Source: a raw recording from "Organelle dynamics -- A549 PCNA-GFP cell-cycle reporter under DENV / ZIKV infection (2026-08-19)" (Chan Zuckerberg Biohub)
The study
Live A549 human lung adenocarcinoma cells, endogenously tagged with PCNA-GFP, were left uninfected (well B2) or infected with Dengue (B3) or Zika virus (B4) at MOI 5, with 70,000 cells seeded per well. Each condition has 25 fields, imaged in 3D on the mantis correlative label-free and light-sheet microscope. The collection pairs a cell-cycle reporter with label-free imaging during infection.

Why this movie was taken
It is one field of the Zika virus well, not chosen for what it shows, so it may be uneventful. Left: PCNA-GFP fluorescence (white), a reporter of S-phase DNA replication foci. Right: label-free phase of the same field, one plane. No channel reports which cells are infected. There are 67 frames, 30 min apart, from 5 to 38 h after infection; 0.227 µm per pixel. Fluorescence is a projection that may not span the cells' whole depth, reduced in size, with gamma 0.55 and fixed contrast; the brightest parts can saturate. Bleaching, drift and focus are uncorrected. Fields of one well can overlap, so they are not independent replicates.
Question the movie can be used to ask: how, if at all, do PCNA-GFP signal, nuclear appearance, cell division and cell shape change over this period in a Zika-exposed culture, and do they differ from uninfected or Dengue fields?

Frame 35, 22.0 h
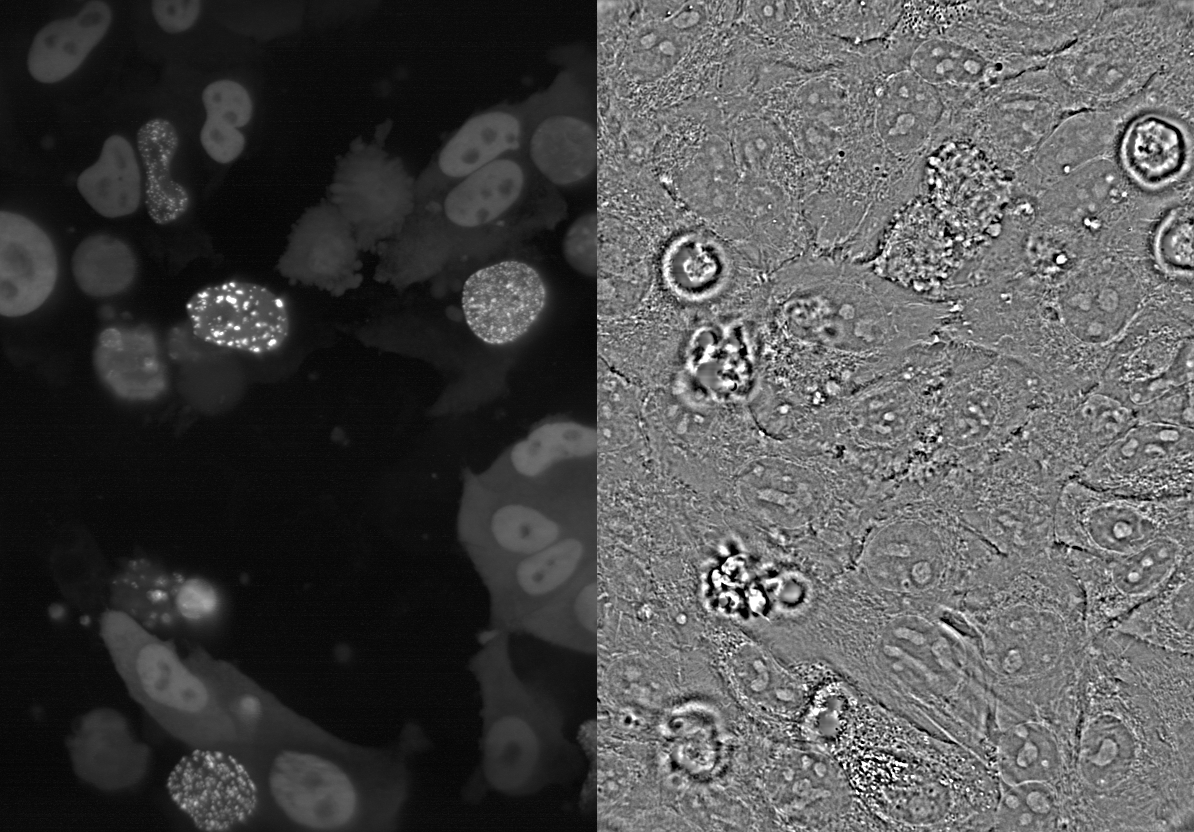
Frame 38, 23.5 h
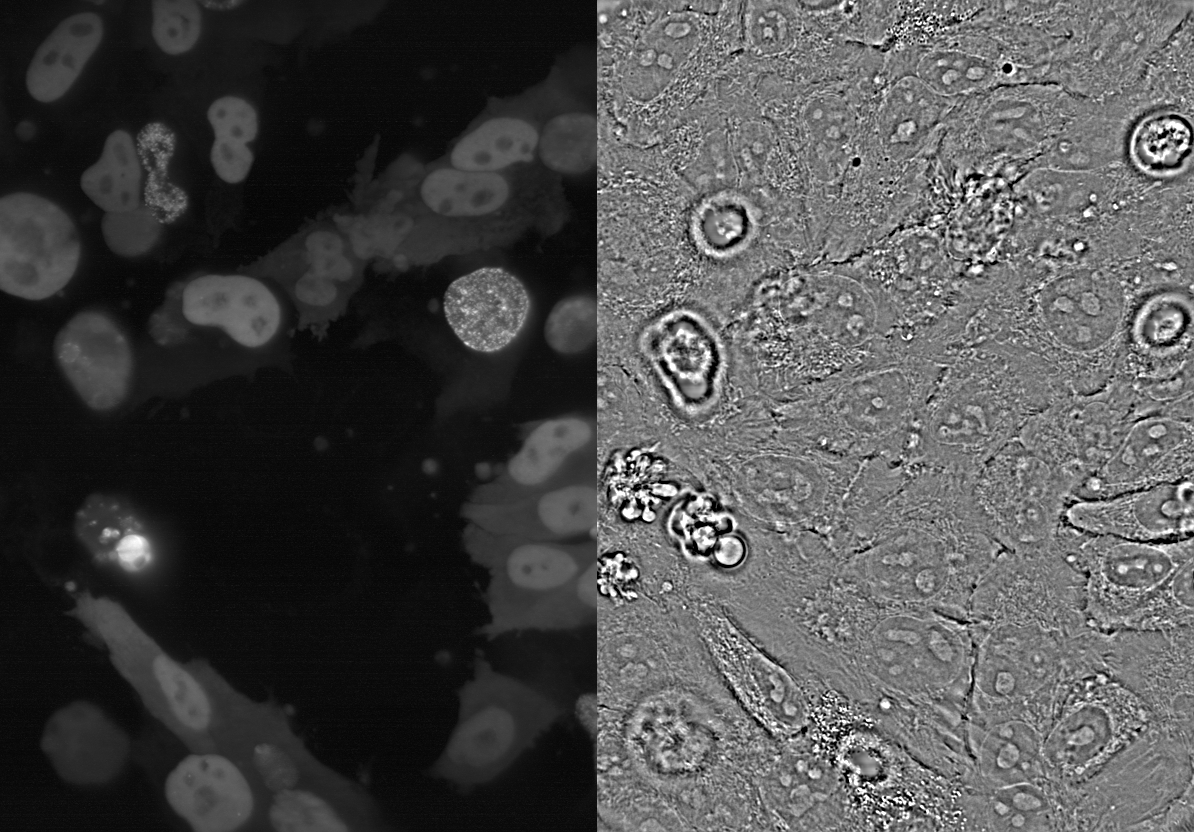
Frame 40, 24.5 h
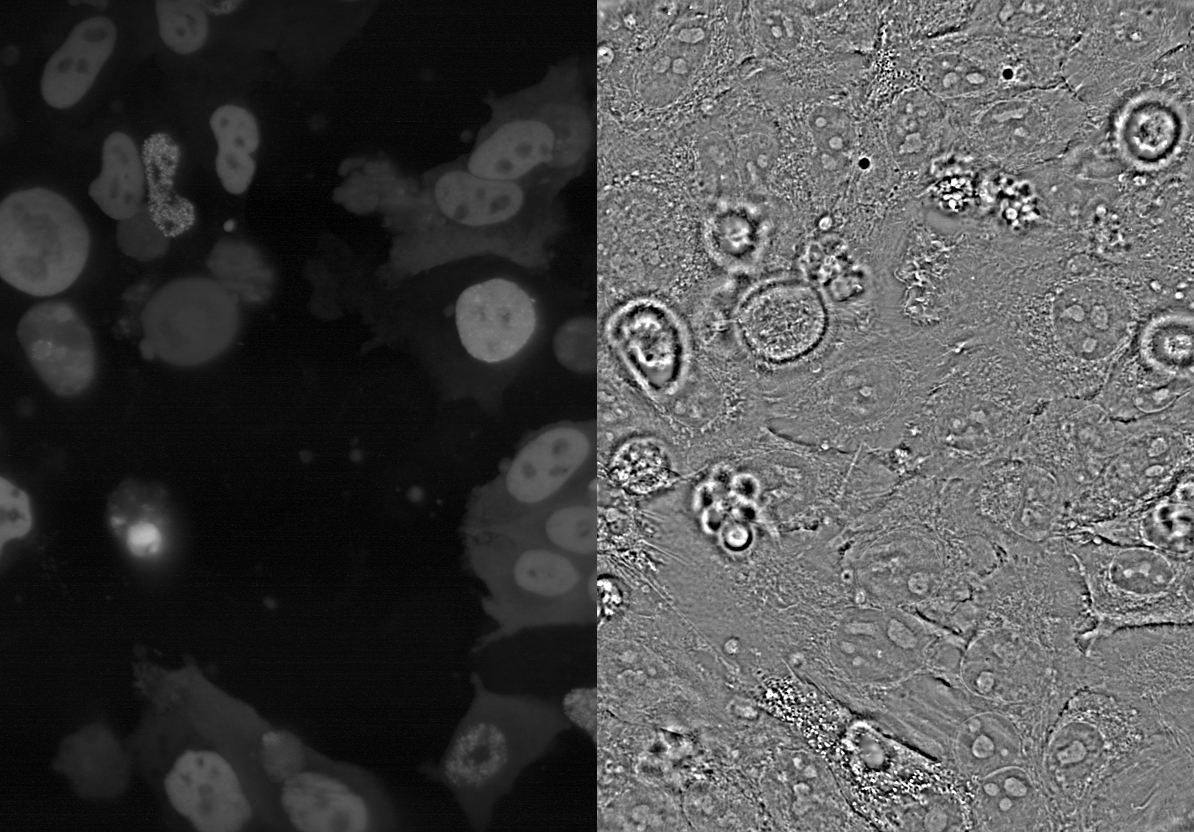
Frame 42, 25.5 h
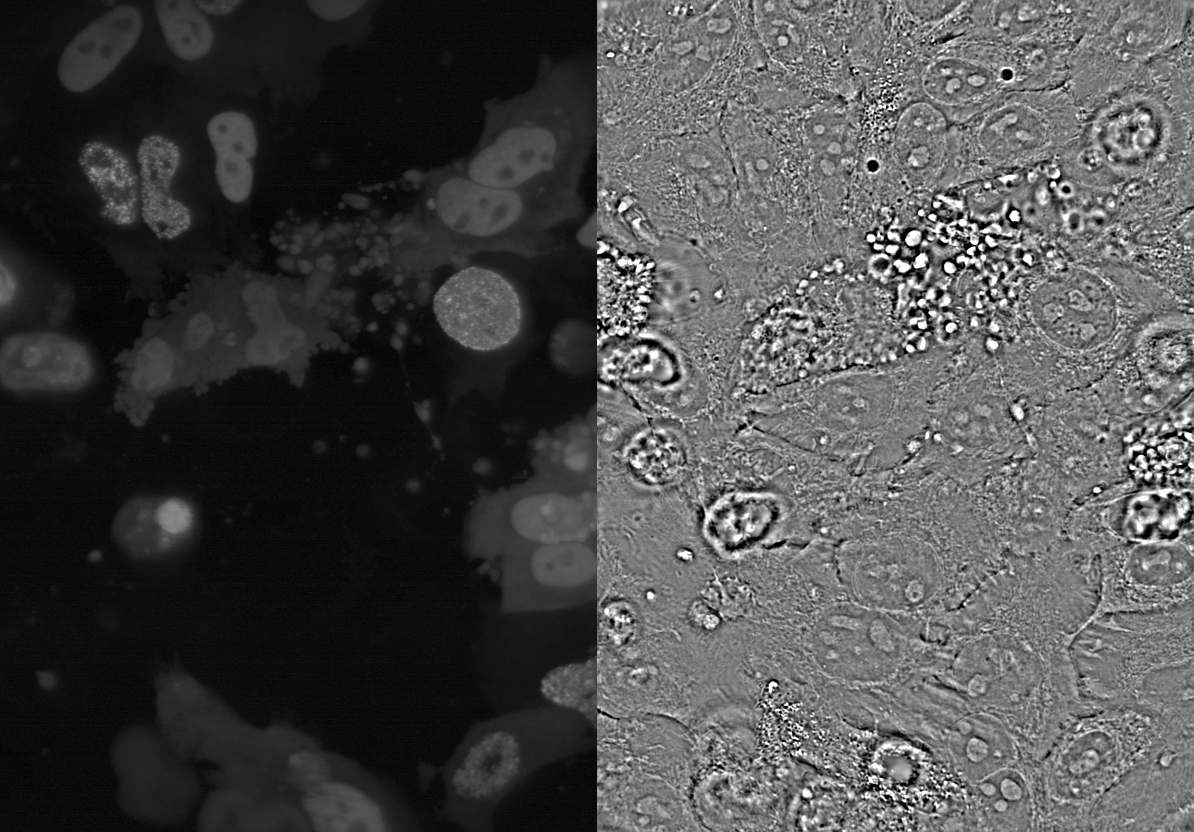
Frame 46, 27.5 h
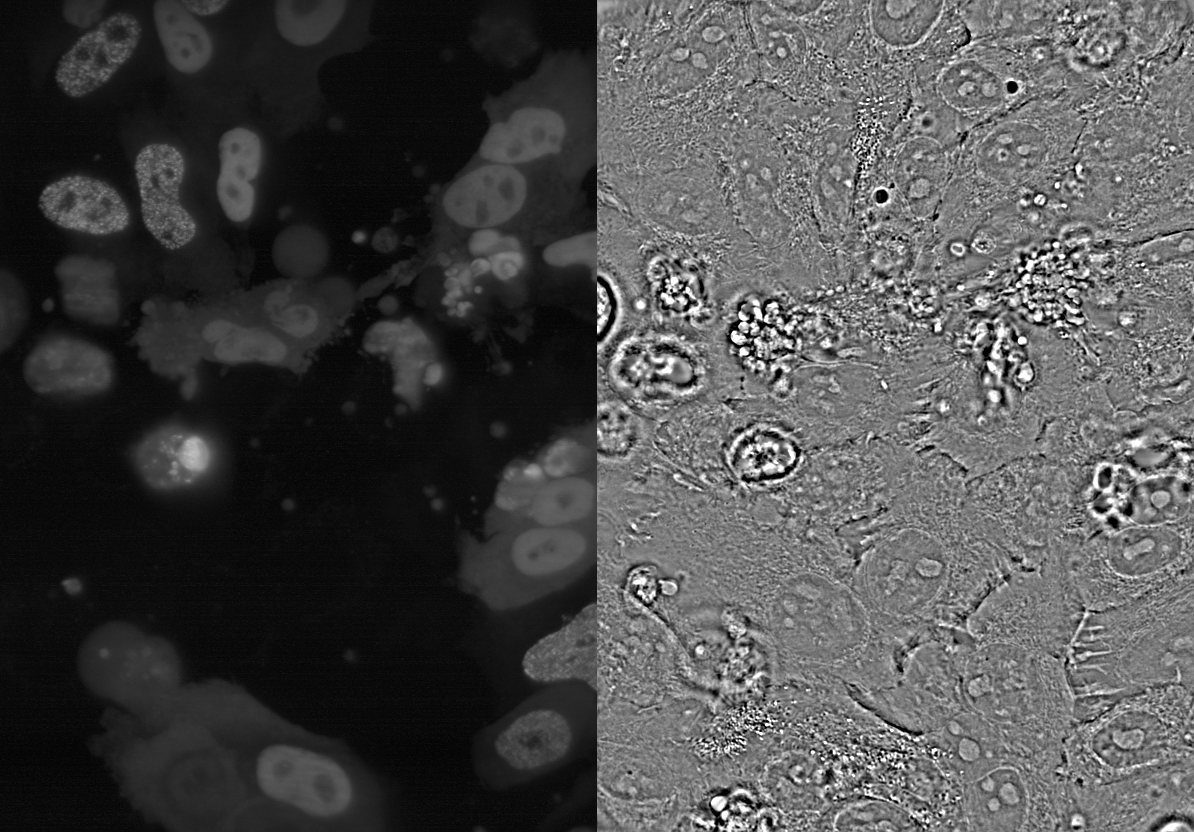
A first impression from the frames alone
PCNA foci vanish, return and vanish again in one S-phase nucleus before its cell dies. The frames show dense fine foci at 23.5 h, an almost smooth nucleus with clear nucleoli at 24.5 h, fine foci again at 25.5 h, a smooth nucleus at 26.5 h and a blebbed, fragmenting cell at 27.5 h. A single loss of foci is expected when S phase ends. Loss and regain within about an hour, with no late-S cluster stage, is not a normal S programme. Inference: PCNA is transiently unloaded and reloaded, as in a replication-stress or nucleotide-shortage pause that briefly recovers before the cell commits to death. Nucleoli stay visible while the foci are absent, which argues against simple defocus, but the projection may not span the whole nucleus.

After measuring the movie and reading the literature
DNA-copying foci switch off, on, off before death
In one cell of a Zika-exposed culture the bright spots marking DNA copying almost vanished part-way through copying, came back faintly in a single half-hourly frame, vanished again, and the cell died; one full and one partial loss-and-return were also found in a Dengue field and none in two uninfected fields, but the cause is untested.

What could not be tested comes first: no channel shows DNA synthesis, single-stranded DNA, damage or infection, and z-planes were unavailable. The cause of what follows is unknown, and the main sequence is one nucleus.

That cell begins replication at about 14.5 h, when its smooth nucleus fills with PCNA foci. They fade at 24.0 h and are almost gone at 24.5 and 25.0 h. At 25.5 h a finer, weaker pattern fills the nucleus; from 26.0 to 27.0 h it is smooth, and at 27.5 h the cell has fragmented. Focus contrast runs 0.216, 0.117, 0.045, 0.044, 0.115, 0.046, 0.045. The first reader saw this correctly; the first loss lasts two frames.

Optics probably did not make it. Blurring the bright frame until foci disappear ruins edge and nucleoli, which stay crisp in the real frames. Neighbouring S-phase nuclei keep foci, by eye. Nucleoplasmic signal rises as foci go. Against this, the raw edge gradient drops in the off frames, and integrated GFP falls 17% over the first loss and 26% by frame 44, so release is accompanied by some loss of signal. The projection may also miss part of the nucleus.

A normal end of replication looks different: 12 of 12 endings in two uninfected fields pass through large bright late-S clusters, and none came back. This nucleus skips that stage. In the Zika fields that is rare: 1 of 17 endings, plus one cell that lost foci while dying. In one Dengue field it is 5 of 10; one of those five regains its foci after about 1.5 h and another dips and recovers. Those two do not die in the frames viewed.

The likeliest account, at about even odds, is interrupted replication with brief reloading. Its plausibility comes from hydroxyurea experiments in which PCNA leaves foci and returns within minutes (PMC11765805), the nearest known result, and from work linking loss of chromatin-bound PCNA to unfinished S phase and death (PMC7619400). New here is only the untreated off-on-off before death. Nucleotide shortage is untested.

The strongest rival is early death. In phase the nucleus develops dark speckles at 25.0 h, one frame before foci return, so the return may mark damaged or condensing chromatin. Whether the returning foci occupy the old sites is unresolved. A549 cells with Zika showed no rise in double-strand breaks at 24 h in PMC9606669.

Ten searches found no report of this in flavivirus-exposed cells. The next test is to count endings without late clusters in all 75 fields, then EdU, RPA, gamma-H2AX and viral antigen.

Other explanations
1. Early death programme (energy or clamp-loader failure, chromatin condensation) strips PCNA, and frame 42 is PCNA on damaged or condensing chromatin, not restarted forks: about 35%. For: phase speckles from frame 41, falling GFP, fragmentation 2 h after frame 42. Against: the two Dengue nuclei do not die in the frames viewed. It may follow an interruption rather than exclude it.
2. Normal S end, then repair-type foci: about 8%. Against: peak p99/median 2.7 in the preceding 4 h versus 3.7-6.0 in 12 uninfected endings. For: an unusually brief late stage could fall between frames.
3. Optical: cell-specific focus shift or a projection that misses part of the nucleus: about 6%. Against: blur simulation, neighbours by eye, redistribution. For: lower raw edge gradient in off frames; z-planes unavailable; a 2D blur is not a full model of defocus in a projection.
4. Frame disorder or tracking swap: about 1%. Against: one isolated, same-sized nucleus through frames 33-45.

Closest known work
PMC11765805 (opened, passages), nearest: same = live loss of PCNA foci in S-phase cells and reloading in the same nucleus. Differs = imposed by hydroxyurea and washout in HeLa, PC3 and DU145; with hydroxyurea alone cells recover. Left as new: a spontaneous (no drug) off-on-off in a virus-exposed culture, ending in death, in 1 nucleus.
PMC7619400 (opened, passages): same = without the replication checkpoint chromatin-bound PCNA is depleted, S phase does not finish and cells die. Differs = drugs and biochemistry, no virus, no single-nucleus off-on in the passages read.
PMC9606669 (opened, passages): A549 with Zika at MOI 1; its Figure 2 caption says infection does not induce double-strand breaks (gamma-H2AX, 24 h). Does not measure PCNA foci in the passages read; argues against widespread breakage as the trigger.
PMC3447815 (abstract only): early, mid and late PCNA patterns in live cells; no interruption mentioned.
PMC6914801 (abstract only): ATAD5 removes PCNA from stalled forks and promotes restart; a possible mechanism, untested here.

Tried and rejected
Defocus by simulated blur (disfavoured; the raw edge gradient in a check points the other way but is confounded by rim foci). Field-wide contrast loss (rejected, by eye in a check, foci-free nuclei flat). Splice, duplicate, saturation (rejected).
Numerical cut for 'no late clusters' (p99/median <=3.2) flagged 8 of 10 Dengue endings; three (frames 17, 24, 53) show clear late clusters by eye and were removed, as was a debris hit in Zika 0109 (frame 67). The frame-24 'return' flag was rejected: that nucleus stays off through frame 29.
Site memory between frames 38 or 39 and 42: correlations 0.36-0.40, no better than frame 41 to 42 (0.38) or 42 to 43 (0.46), some at the rotation limit: unresolved.
A check values before frame 33 discarded (wrong nuclei). Scripts in checks failed. Corrected from my first draft: nuclear GFP is not conserved. No tool calls remained for further tests.

